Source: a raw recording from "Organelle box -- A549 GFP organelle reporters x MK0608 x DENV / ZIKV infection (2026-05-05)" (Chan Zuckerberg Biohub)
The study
Live A549 human lung adenocarcinoma cells carry one GFP organelle marker and one mCherry virus sensor. They are left uninfected or given dengue or Zika virus, with the antiviral MK-0608 (blocks viral genome replication) or its solvent DMSO, and imaged in 3D every 6 h on a spinning-disk confocal.

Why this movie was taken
It is one of many fields, from the Zika plus DMSO well (E4); uninfected wells with DMSO or 30 µM MK-0608 are the comparisons for this marker. Top left: GFP-SEC61B (endoplasmic reticulum), maximum projection, perhaps not the cells' full depth. Top right: label-free phase, one plane. Bottom left: mCherry pAL17, a Zika translocation sensor; from general knowledge, such sensors are anchored in the endoplasmic reticulum and are released to enter the nucleus if viral protease cuts them. Bottom right: merge, GFP green, mCherry magenta. 0.353 µm per pixel; gamma 0.7, bright parts can saturate. Three frames, 0, 6 and 12 h after the first; filming began a few hours after virus was added, dose not given. Later frames, with no cells in focus, were cut. Cells can move, divide or detach between frames; bleaching, drift and focus are uncorrected.

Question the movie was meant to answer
In a Zika-exposed well without antiviral, do the endoplasmic reticulum marker, the sensor's location and cell shape change over 12 h, and in which cells?

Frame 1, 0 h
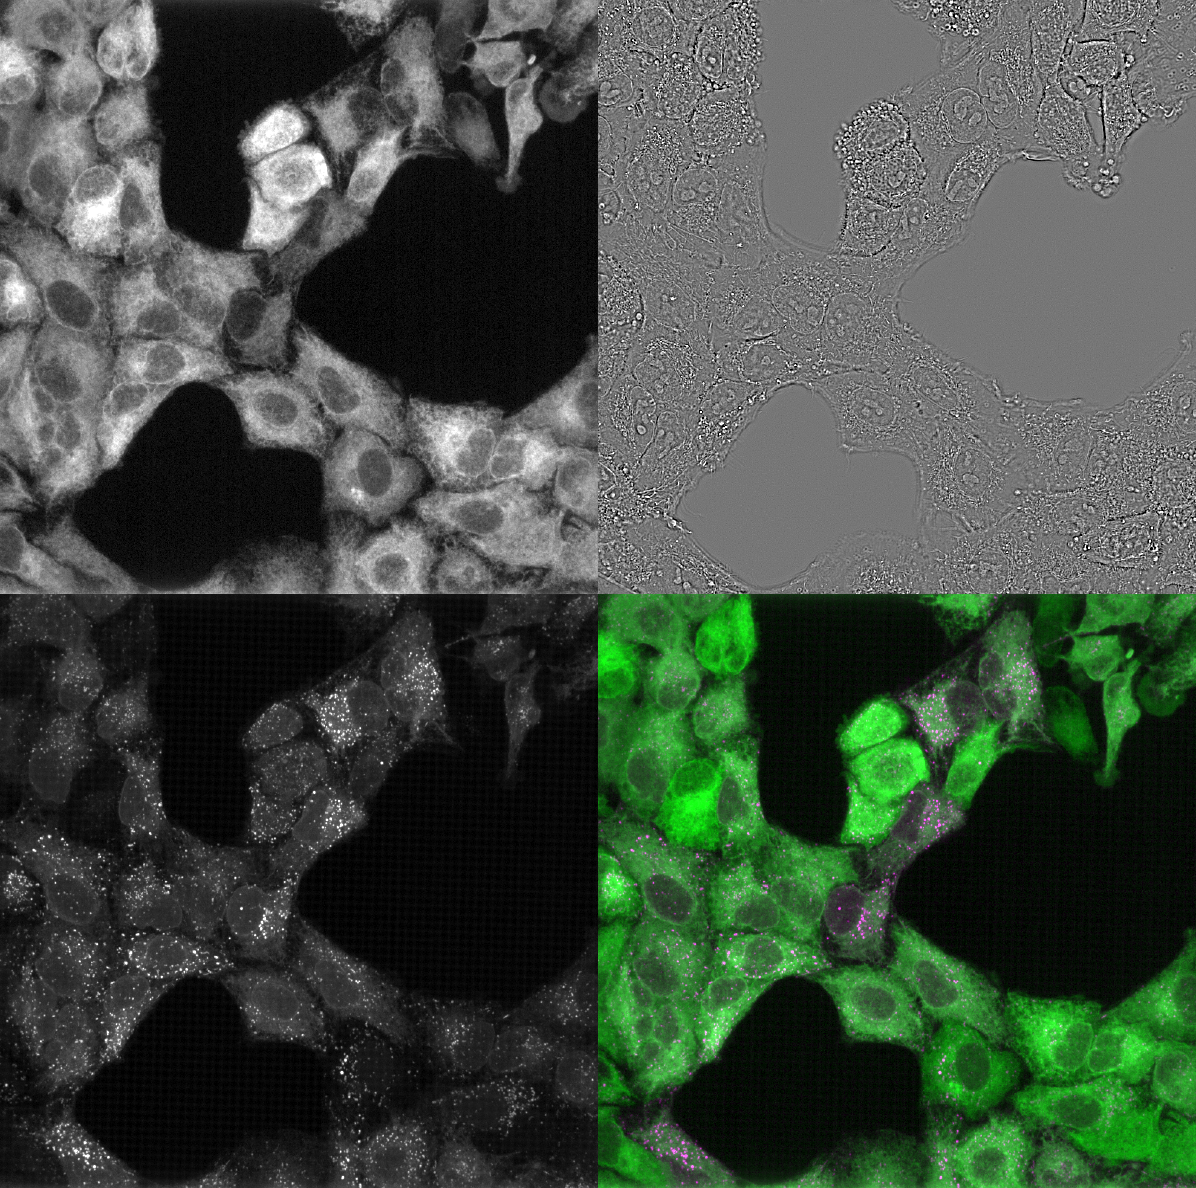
These A549 cells carry their endoplasmic reticulum (ER) as one continuous membrane system, from the nuclear envelope out to the cell edge. SEC61B sits in that membrane beside the channel that admits new proteins. Zika virus uses the same membrane to make its polyprotein and, in other work, remodels it into replication compartments (PMC10754076). Its NS2B-NS3 protease cuts the polyprotein and should also cut the pAL17 sensor, freeing mCherry to enter the nucleus. With no MK-0608 here, genome replication is unblocked.

At this point, a few hours after exposure, most cells look structurally intact: they spread in a connected sheet around open gaps, and SEC61B fills their cytoplasm and rims dark, mostly oval nuclei. A few cells already have lobed or multiple nuclei, as some uninfected cells do, so lobing alone does not mark infection. SEC61B level varies widely, with a compact trio especially bright, probably reflecting expression and cell thickness. The sensor is mostly in cytoplasmic puncta, often beside the nucleus, over a weak diffuse signal. Uninfected cells have the same puncta, so they do not report infection; they may be mCherry accumulating in lysosomes. In the cells examined, diffuse sensor is about as strong over the nucleus as over the cytoplasm, or weaker. The SEC61B-poor cell at the narrow bridge between gaps only seems to have a sensor-rich nucleus, because little SEC61B masks it in the merge, so nothing yet shows cleavage. A few narrow, blebbing cells at one gap's edge already look stressed, from an unknown cause.

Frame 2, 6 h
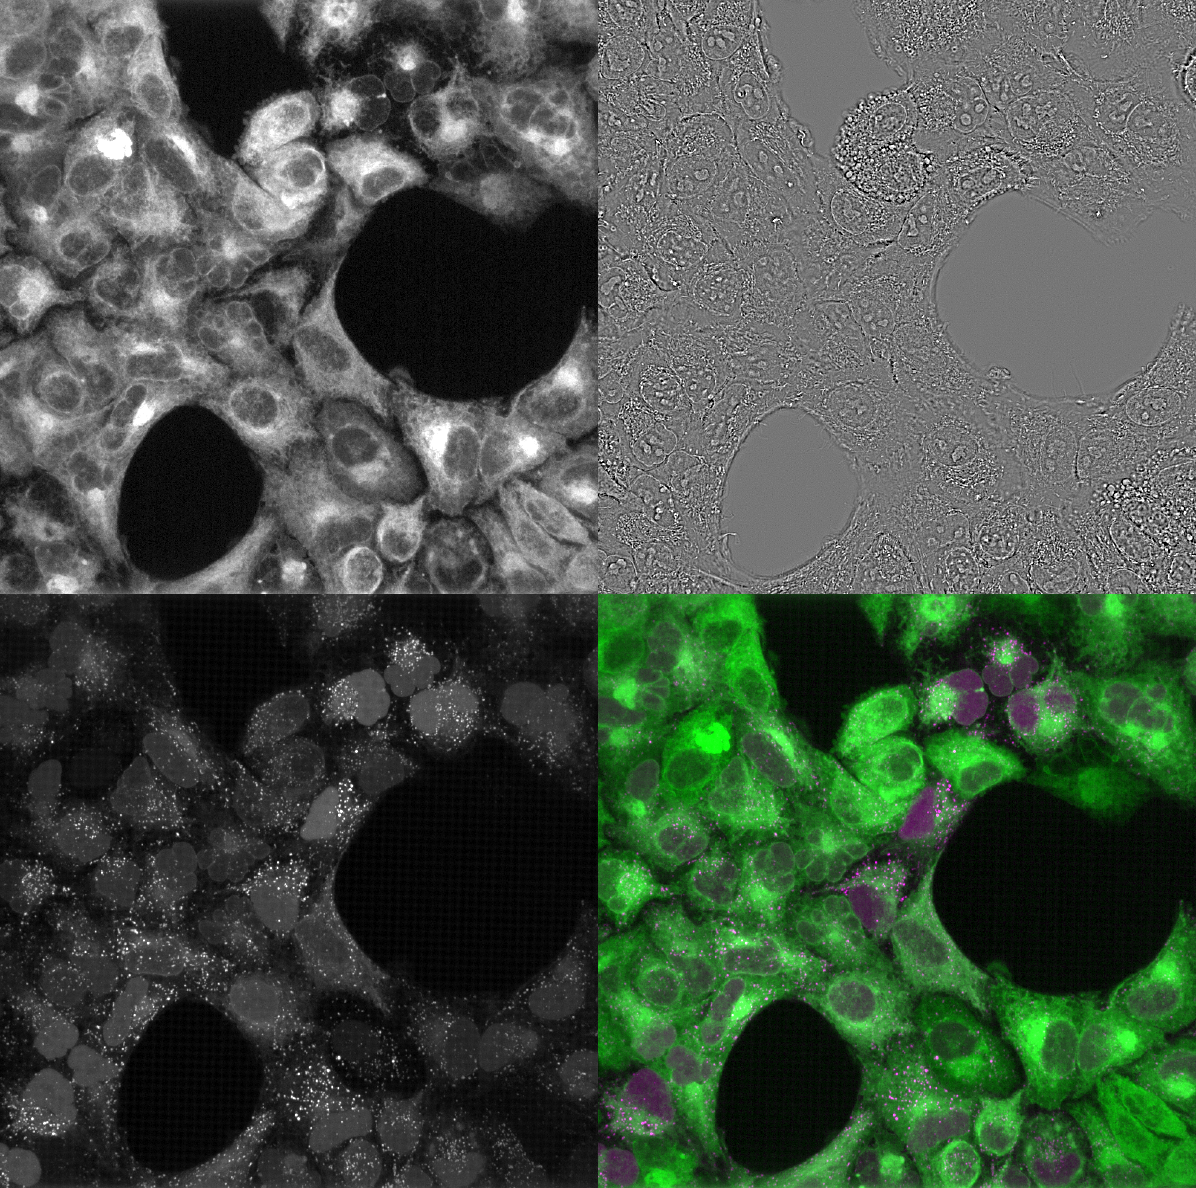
Viral protease now appears active in many cells, because the sensor fills their nuclei as a diffuse signal while puncta remain in the cytoplasm. The nuclear sensor is no longer confined to SEC61B-poor cells, so weak ER signal in the merge cannot explain it. Uninfected wells, with or without MK-0608, show no comparable nuclear filling over the same hours, which argues against simple leak of free mCherry and implies that viral protein is being made.

The ER has changed too: in many cells SEC61B is concentrated in a dense mass beside the nucleus, with thinner network outside. Dense SEC61B masses rise from about 24 to 41 in this field, whereas they do not accumulate in uninfected fields. More nuclei are lobed, most clearly around a central ER mass near the upper gap; sensor fills those lobes, arguing against vacuoles. Zika gathers ER into a compartment beside the nucleus and bends the nucleus around it in other cells (PMC8699624), so this is probably remodelling, although uninfected cells can also have lobed nuclei. The response is uneven: some cells, including members of the bright trio, keep smooth nuclei without nuclear sensor enrichment. One cell with an intense ER mass makes very little sensor, yet its nucleus is now faintly but clearly above its cytoplasm, so it too has probably begun to cleave it.

Cells have also spread or migrated into the gaps, which shrink from about 30% to 17% of the field. Infection has not stopped movement, and uninfected sheets close gaps too. The blebbing cells' fate is unclear.

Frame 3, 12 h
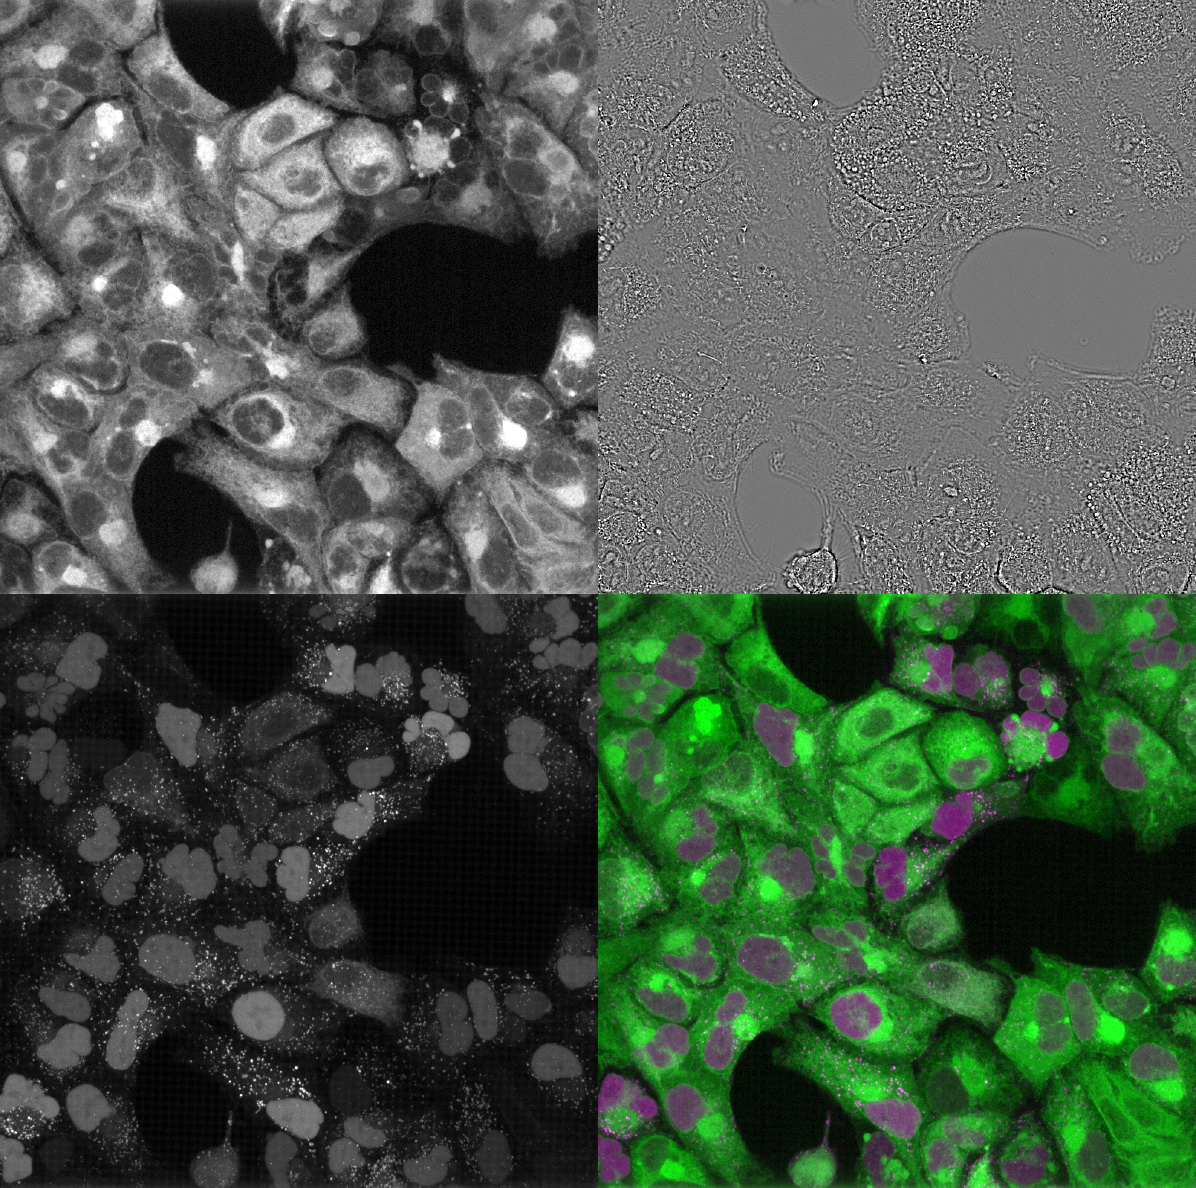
Protease cleavage of the sensor has probably spread and accumulated: diffuse mCherry now fills more nuclei and fills them more strongly, although puncta persist. The cells' typical diffuse sensor level outside the bright nuclei has meanwhile fallen, with the field's median down by about a quarter, a loss uninfected fields do not show. Sensor is therefore moving from the ER pool into nuclei as well as being made. One cell between the two lower gaps shows the sequence: its nuclear sensor roughly doubled, to about five times its cytoplasm, while SEC61B condensed into a crescent against it.

ER remodelling has advanced in parallel. In many cells the broad perinuclear SEC61B density is now a compact mass, and the nucleus is indented, kidney-shaped or lobed around it, fitting a growing replication-membrane hub that pushes on the nucleus. The masses are more numerous but cover a similar share of cell area, as expected if ER is being packed more tightly. Near the upper gap, one cell has contracted, its nuclear lobes splayed around a beaded ER mass.

The response remains uneven. Two of the bright trio keep spread ER without nuclear enrichment; where the third lay there are now two smaller bright cells, perhaps its daughters, also unenriched. A rounded neighbour now has an indented, sensor-positive nucleus, perhaps a later infection. The cell with little sensor has gained further nuclear signal, about five times its clear cytoplasm, so its weak expression hides a response.

Neighbours still advance into the gaps, so most cells remain attached and motile; one has rounded on a thin tether, without clear nuclear sensor, so its cause is uncertain.

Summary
Zika virus makes and processes its proteins at the endoplasmic reticulum (ER), where its NS2B-NS3 protease should also cut the pAL17 sensor and free mCherry to enter the nucleus. At 0 h, SEC61B filled the cytoplasm of most A549 cells around mostly oval nuclei, and the sensor lay mainly in cytoplasmic puncta, with no clear nuclear enrichment. By 6 h, diffuse sensor filled many nuclei, SEC61B had gathered into dense perinuclear masses and more nuclei were lobed, so probable protease activity and ER remodelling appeared within the same interval. By 12 h, more nuclei held stronger sensor signal while diffuse sensor elsewhere fell, and the ER masses had become more compact, with nuclei indented or splayed around them. Uninfected wells showed neither nuclear filling nor accumulating ER masses. This fits a growing replication-membrane hub pressing on the nucleus, as described for Zika in other cells (PMC8699624), although no viral component was imaged. The response was uneven: some cells kept spread ER and no nuclear sensor. Most cells stayed attached and moved into the gaps; a few contracted or rounded.

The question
Yes, the ER marker and sensor change clearly; cell shape changes less. Between 0 and 6 h the sensor becomes nuclear in many cells and their ER condenses, often beside lobed nuclei; 12 h shows both further advanced. Dense SEC61B masses rise from about 24 to 41 to 51 in this field, but do not accumulate in three uninfected fields. A second field of the Zika well repeats the response. The cell between the two lower gaps gains strong nuclear sensor and an ER crescent between 6 and 12 h. Members of the bright trio and cells beside the large gap retain cytoplasmic sensor without nuclear enrichment at 12 h, which, with the uninfected wells, argues against uniform leak. A cell with very little sensor still shows faint nuclear enrichment from 6 h. Most cells stay spread, and gaps close in uninfected wells too. Attribution to Zika is therefore well supported, though only three uninfected fields were compared, without viral staining, and six-hour gaps leave the order of events and some cell identities uncertain.

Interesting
1. Some nuclei split into several lobes around one ER mass. The mass may push on the nucleus, perhaps at the centrosome, which associates with Zika's ER-derived compartment in other cells (PMC8699624). Failed mitosis could also produce lobes, and a few lobed nuclei are present at 0 h and in uninfected wells, though without dense ER masses. Confidence is high for the shape, low for the cause. Test with DNA, lamin, centrosome and NS3 or dsRNA staining, microtubule disruption, and imaging every few minutes.

2. Two members of the SEC61B-bright trio, and two smaller bright cells where the third lay, stay unresponsive among responding neighbours. They may be related cells that resist infection, were missed by virus or are infected later. Confidence is low with so few cells. Test by relating initial SEC61B level to time of nuclear entry across fields, with viral-antigen staining at the end.

3. Sensor puncta persist while nuclei fill, suggesting an mCherry pool that protease cannot release. Uninfected cells have the same puncta, and mCherry is known to keep fluorescing in lysosomes (PMC3931630). Confidence is moderate for separate pools, low for lysosomes. Test by co-imaging LAMP1 or a lysosomal dye, and with a protease-dead or uncleavable sensor.

